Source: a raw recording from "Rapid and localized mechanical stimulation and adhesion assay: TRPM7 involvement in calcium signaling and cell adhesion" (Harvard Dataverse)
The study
The authors vibrate a glass probe on a soft gel beside human umbilical vein endothelial cells (HUVECs) and record intracellular calcium. One series varies the gel coating to vary adhesion; another compares TRPM7 siRNA with non-targeting siRNA.

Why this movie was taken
It is one of many recordings in the coating series, here on 20 kPa polyacrylamide with no crosslinker or fibronectin and no siRNA (condition read from the file name). Left: DIC. Right: same field, YPet/ECFP ratio of the Cameleon calcium sensor (higher = more calcium), log colour scale: blue <=1.5, cyan 2.0, green 2.7, yellow 3.7, red >=5. Brightness follows sensor fluorescence; colour in dim areas is unreliable. 40x widefield, 37 C, pixel size about 0.4 µm (inferred). 16 unevenly spaced frames at 0, 30, 60, 90, 120, 205, 210, 220, 230, 241, 252, 262, 292, 322, 352 and 382 s. The stimulus fell between frames 5 and 6, while imaging was paused: the probe was set about 6 µm from the cell edge, vibrated briefly (about 207 Hz) and lifted. The vibration is not filmed and probe position is not logged. Channels were smoothed, background-subtracted and aligned; no bleach or drift correction.

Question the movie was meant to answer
Does the calcium ratio or the cell's appearance differ before and after the vibration on an uncoated gel, and if so where and when?

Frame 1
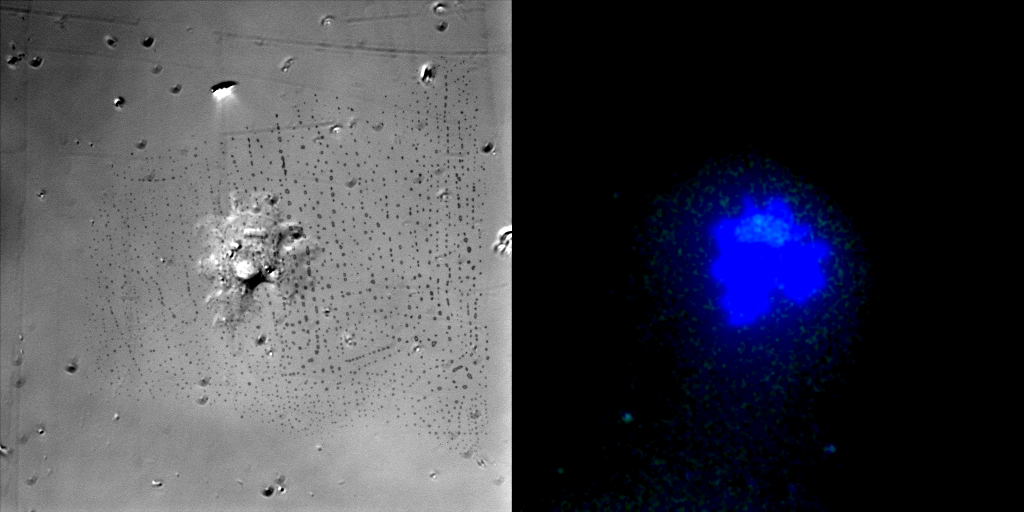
A single human endothelial cell is sitting at rest, with low calcium, before any stimulus. Endothelial cells line vessels and convert mechanical force into chemical signals. They normally keep cytosolic calcium near 100 nM by pumping it out of the cell and into the endoplasmic reticulum; force can raise it through stretch-sensitive channels such as TRPM7 (a candidate in this study) or through store release. When calcium binds calmodulin in the Cameleon sensor, ECFP passes more energy to YPet and the ratio climbs.

The probe will vibrate the gel beside the cell, so strain has to reach the membrane and cytoskeleton through whatever attachments the cell has made. Integrins find little ligand on bare polyacrylamide, so this condition tests whether weak adhesion limits the response.

The cell fits that picture: it is compact, lobed and granular, thick at its centre, with short ragged margins instead of a broad thin lamella. It may be poorly anchored or unhealthy; one frame cannot say. The sensor reads at or below about 1.5 in nearly all of the cell, except for an oval patch slightly higher, still under 2. The patch's size would suit a nucleus, but it could be a local calcium or sensor difference. Nothing yet indicates a calcium transient.

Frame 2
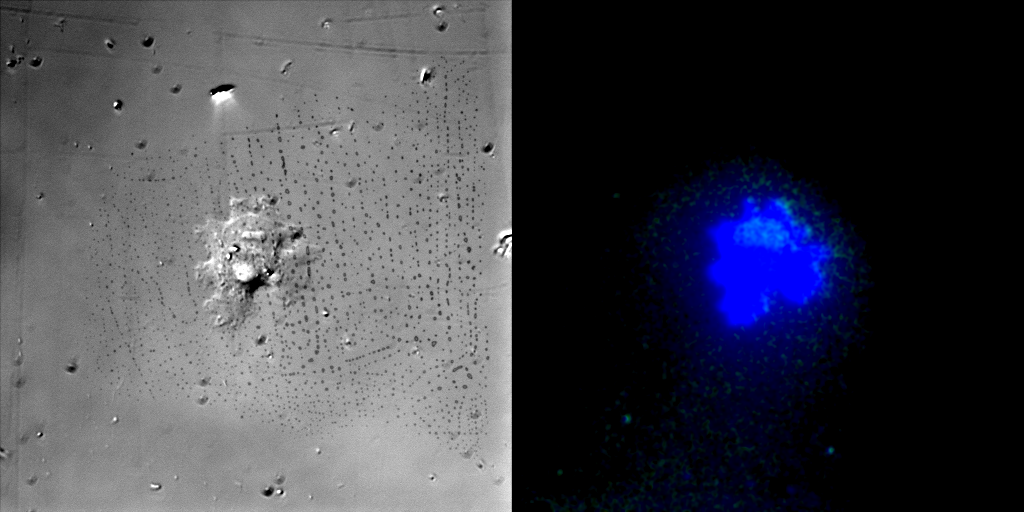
The cell is still holding calcium low, 30 s into the baseline by the recording's schedule. Its interior stays at or below a ratio of about 1.5, so pumps and stores are probably keeping pace with any leak, and no spontaneous transient has crossed the cell. The slightly higher oval patch persists in the same part of the cell. That makes it a stable feature, such as the nucleus or a region where the sensor reads differently, rather than a brief calcium release.

A thin, weakly raised rim has appeared along one side of the cell. It follows the edges facing the same way, including the edge in the cleft between two lobes, while the opposite edges do not change. Calcium entering through membrane channels could be one-sided, but this pattern fits a small shift between the two sensor exposures better.

The cell keeps its compact, lobed outline and granular centre, with no clear spreading, retraction or blebbing.

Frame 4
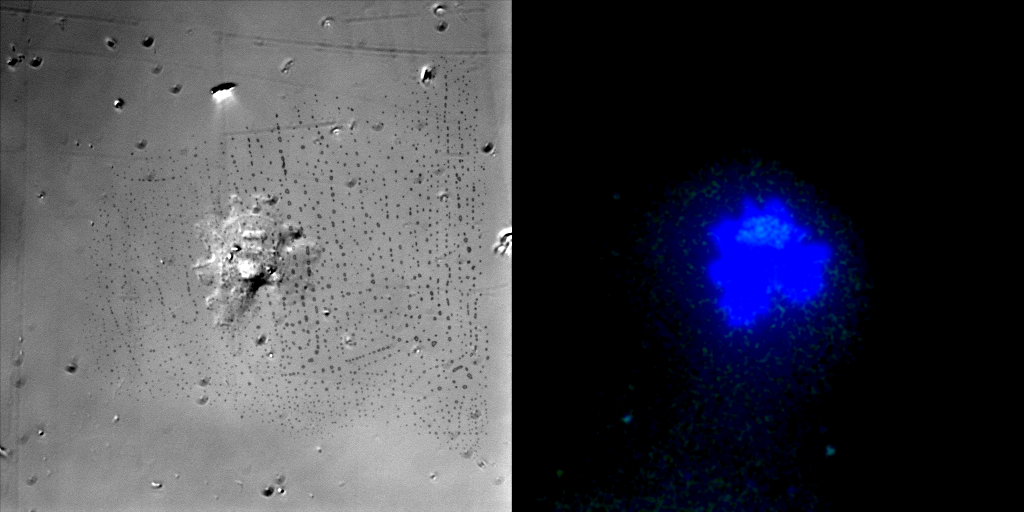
The cell is still at resting calcium near the end of its baseline (frame 4, 90 s on the recording's schedule). Its ratio stays at or below about 1.5, with no spontaneous spike or wave in the frames sampled, although a brief event between exposures could be missed. The raised rim seen earlier was gone by the next frame, and only a faint trace now lies along different, lower edges. That wandering supports a shift between exposures over calcium entry. The oval patch has held its place and level, as a nucleus or fixed sensor difference would.

The cell's outline in the sensor image is holding to within about 1 µm, so its lobes are neither extending nor withdrawing much at rest. Small projections and folds at the top and on the lower lobe do look different from the first frame. Actin-driven ruffling of a weakly anchored edge could do this, but debris on the gel has shifted and changed appearance too, so focus contributes. Later shape changes must exceed this quiet background to count as a response.

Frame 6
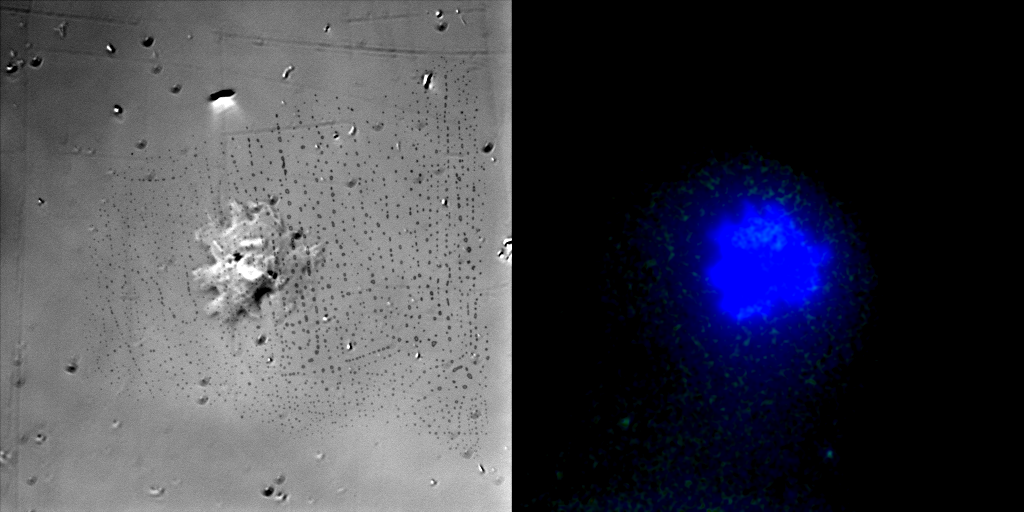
The cell has now been vibrated, and its body still reads as resting calcium while its lower lobe has begun to pull in. This is the first frame after the stimulus (frame 6, 205 s by the recording's schedule). The Cameleon ratio stays at or below about 1.5, with no wave from any edge. The oval patch, steady through the baseline, has dropped slightly, from about 1.61 to 1.56. A faint raised patch borders the lower lobe, but it is no stronger than the rims seen at rest, so it is not good evidence of calcium entry. Strain may have coupled poorly to a weakly anchored membrane, but the roughly 85 s gap could hide a brief transient, and a delayed one could still come.

Across the pause the lower lobe's tip moved about 2.5 µm back toward the cell body once stage drift is removed, and the cleft beside it filled by 3 to 4 µm, while most of the remaining margin stayed put. Contraction or loss of grip in that lobe would do this. The focus also shifted, which explains the stronger surface relief, the softer sensor outline and possibly the fainter patch, but blurring alone does not shorten the lobe.

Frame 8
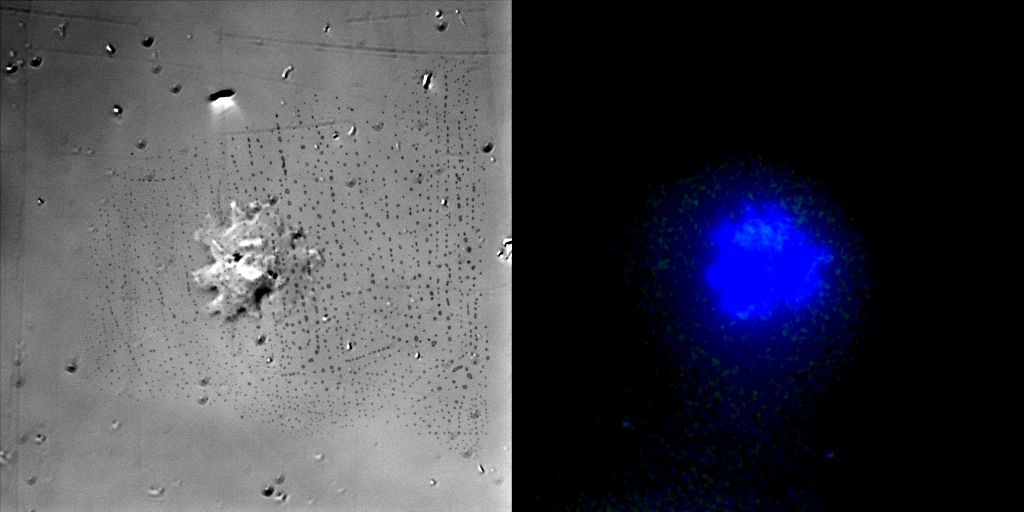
The cell is still holding resting calcium 15 s further into the post-vibration period (frame 8, 220 s on the recording's schedule), while its lower lobe keeps withdrawing. Its ratio stays at or below about 1.5 with no spreading wave, so the closely spaced frames are starting to argue against a delayed response. The raised patch bordering the lower lobe was gone within 5 s and faintly back 10 s later, without growing or spreading. That looks like edge or sensor noise, not sustained calcium entry. The oval patch persists at its reduced level.

The lower lobe's tip has moved about another 1.5 µm toward the cell body, making about 4 µm since the last baseline frame. Its short projections and fringe otherwise look almost the same across these three frames and focus is steady, so refocusing is an unlikely cause of this step. Actomyosin pulling in a loosely held lobe could do it without a calcium rise. HUVECs also retract parts of their edge spontaneously over minutes (PMC11378911), so the timing alone does not tie it to the vibration.

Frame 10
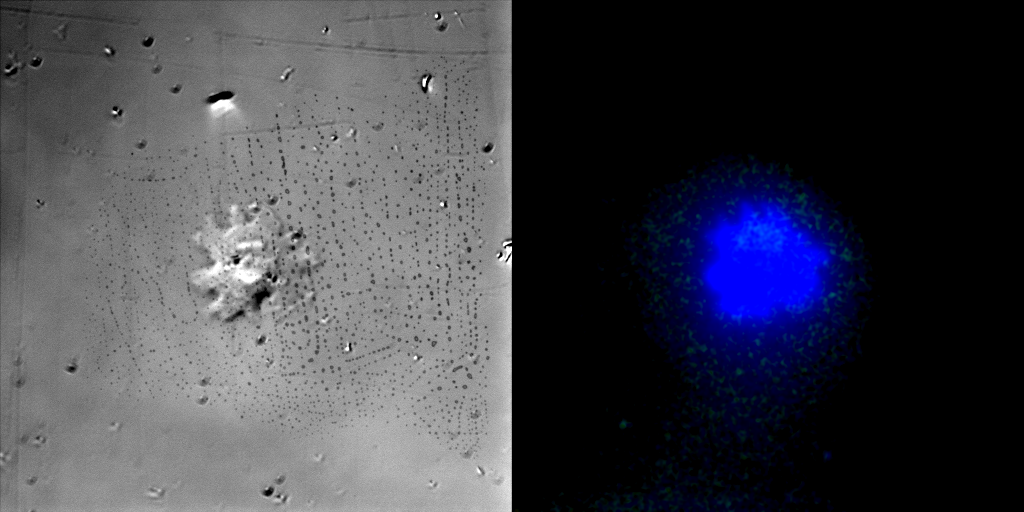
The cell is still keeping calcium at rest 36 s after imaging resumed (frame 10, 241 s on the recording's schedule). Its Cameleon ratio remains at or below about 1.5 across the body. The oval patch keeps its place and low level, apart from a dip at 230 s, and the small raised traces at the cell's edge change from frame to frame without spreading inward. A delayed or slowly building calcium wave is therefore becoming less likely, although a brief response during the pause remains possible. Either the vibration did not open enough channels through this cell's probably weak attachments, or the cell cannot respond; resting calcium alone cannot separate these.

The lower lobe stays short, and its tip has barely moved since 220 s, so the fast part of the retraction seems to be over. The margin looks softer and its short projections less distinct, mainly in this last frame. Debris on the gel also changed appearance, so a focus shift is the likelier cause of that softening.

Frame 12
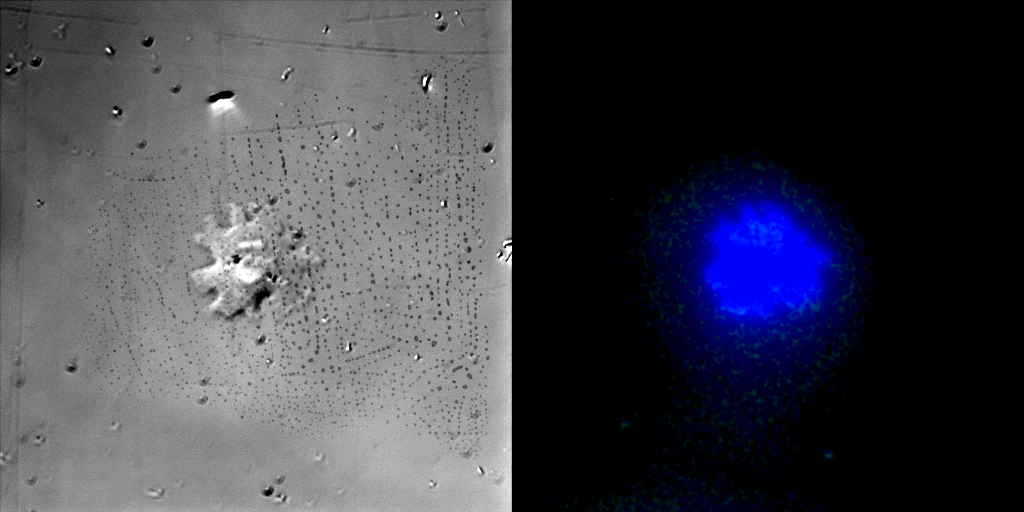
The cell is still at resting calcium 57 s after imaging resumed (frame 12, 262 s on the recording's schedule). Its Cameleon ratio stays at or below about 1.5 through the body, and the oval patch remains in place but is now fainter, at about 1.53.

A thin raised trace follows the edges of the lower lobes, but it is probably not calcium entering there. One frame earlier that margin was flat and the weak trace lay along the upper outer edge instead. The trace has not spread inward, and a speck outside the cell rises with it, so a small shift between the two sensor exposures explains it better.

The lower lobe has continued to shorten slowly, by about another micrometre since 241 s, and its tip now lies about 5 µm nearer the cell body than before the vibration. The cleft beside it stays filled, and the rest of the outline has hardly moved, so this is a local retraction and not a rounding of the whole cell. The closely sampled post-vibration frames thus show no delayed calcium response, though the pause remains unobserved.

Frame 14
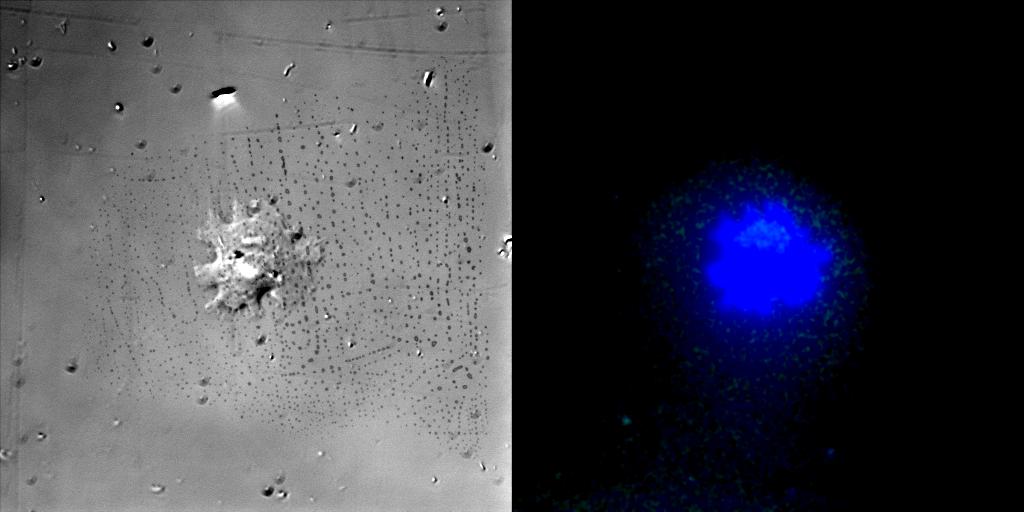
The cell is still holding low calcium about two minutes after imaging resumed (frame 14, 322 s on the recording's schedule). Its body stays at a ratio of about 1.5 or below. The raised trace along the lower lobes was gone by the next frame and has not returned, which supports misregistration over calcium entry. The oval patch has become modestly clearer over two frames, reaching about 1.57, still below its baseline of about 1.61, and it does not spread. Focus or the sensor reading differently there is likelier than a local calcium rise.

The cell's projections look thinner and its relief stronger in this last frame. The cell and nearby debris shifted together and the sensor outline sharpened, so the focus has moved part of the way back toward its baseline setting, which probably explains much of this. The lower lobe did not come back with the focus: its tip is still between 5 and 6 µm short of its baseline position and the cleft is still filled. That makes a real withdrawal of the lobe likelier than an optical effect.

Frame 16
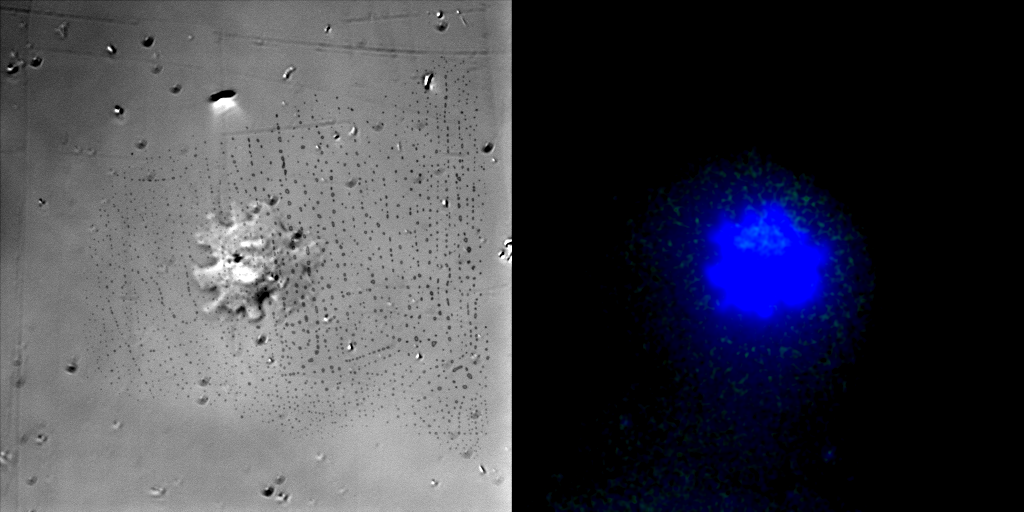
The cell ends the recording at resting calcium, about three minutes after imaging resumed (frame 16). Its body stays at a ratio of about 1.5 or below, with no wave, and the oval patch keeps its place at about 1.57. The trace along the lower lobes came back faintly at 352 s while a speck outside the cell also rose, then vanished, which again fits misregistration.

The cell's lobes look smoother and the clefts softer in this last frame, but debris blurred and shifted with the cell, so refocusing and drift explain that better than relaxation or spreading. The lower lobe shows no recovery: its tip ends about 6 µm nearer the cell body than in the last baseline frame, and the cleft beside it is filled.

Across the movie, the cell shows no calcium wave, but it does retract one lobe, fastest across the pause and the first 15 s after it. Without a sham probe approach the vibration cannot be named as the cause. For the missing calcium response, poor force transfer through weak adhesions is plausible, but a transient during the 85 s pause, an unresponsive or unhealthy cell, or an insensitive sensor would look the same.

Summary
Endothelial cells keep cytosolic calcium low by pumping it out and into stores; force can raise it by opening stretch-sensitive channels or triggering store release, if strain reaches the cell through its attachments. On fibronectin-coated gels, vibration of this kind raised calcium throughout 80% of HUVECs and locally in the rest (PMC3203865). On this uncoated gel the single cell was compact, lobed and granular, probably weakly anchored. Through the baseline (0-120 s, recording schedule) its Cameleon ratio sat at or below 1.5, the bottom of the display scale, apart from an oval patch near 1.6. Its outline held to within about 1 µm.

After the unfilmed vibration, from 205 to 382 s, no calcium wave or sustained rise appeared. Weak edge traces came and went without spreading, as they had before it.

The cell did change shape. Its lower lobe shortened by about 2.5 µm across the pause, by 4 µm at 220 s and by about 6 µm at the end, and the cleft beside it filled in, while the rest of the margin moved little.

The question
The movie answers this partly. Calcium shows no clear difference: the body reads similarly low at 0-120 s and 205-382 s, including the closely spaced frames at 205-262 s. The oval patch dropped slightly, from about 1.61 to 1.56, and stayed lower, which focus could explain. A transient confined to the 85 s pause, or a rise that stayed under 1.5, could have been missed.

Appearance does differ, at the lower lobe, between 120 and 205 s and onward. Focus shifted too, but blurring does not shorten the lobe, and it stayed short when focus partly returned at 322-352 s. The change exceeds the baseline drift, but the vibration cannot be credited without a sham. Missing coating does not rule out a response: two other uncoated cells in this dataset showed strong local calcium rises at one margin just after vibration.

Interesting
1. The lower lobe retracted without a visible calcium rise. HUVECs retract parts of their edge for minutes without any stimulus, with Rho active there (PMC11378911), so this may be spontaneous, or the vibration may have loosened weak attachments. In two other uncoated cells the margin on the same side also drew in across or soon after the pause, which hints at a probe effect, but the probe position is not logged. Confidence that the lobe shortened is fairly high; the cause is open. Test by filming through vibration and sham approaches, with an actin reporter and with or without Rho-kinase or myosin inhibition.

2. The oval patch is probably the nucleus: it overlies a smooth oval region enclosing a dense bar-like body, possibly a nucleolus, and in another uncoated cell a similar patch overlies a clear nucleus. Nuclear calcium normally follows cytosolic calcium (PMC8467696), so the standing difference is more likely sensor behaviour, thickness or background than calcium. Test with a nuclear dye and calibration at minimum and maximum calcium.

3. The granular, poorly spread cell shows no spontaneous calcium activity in the sampled frames. It may be quiescent, or too unhealthy to signal; I cannot tell which. Test with viability dyes, then histamine or ATP followed by ionomycin, comparing cells on coated gels.

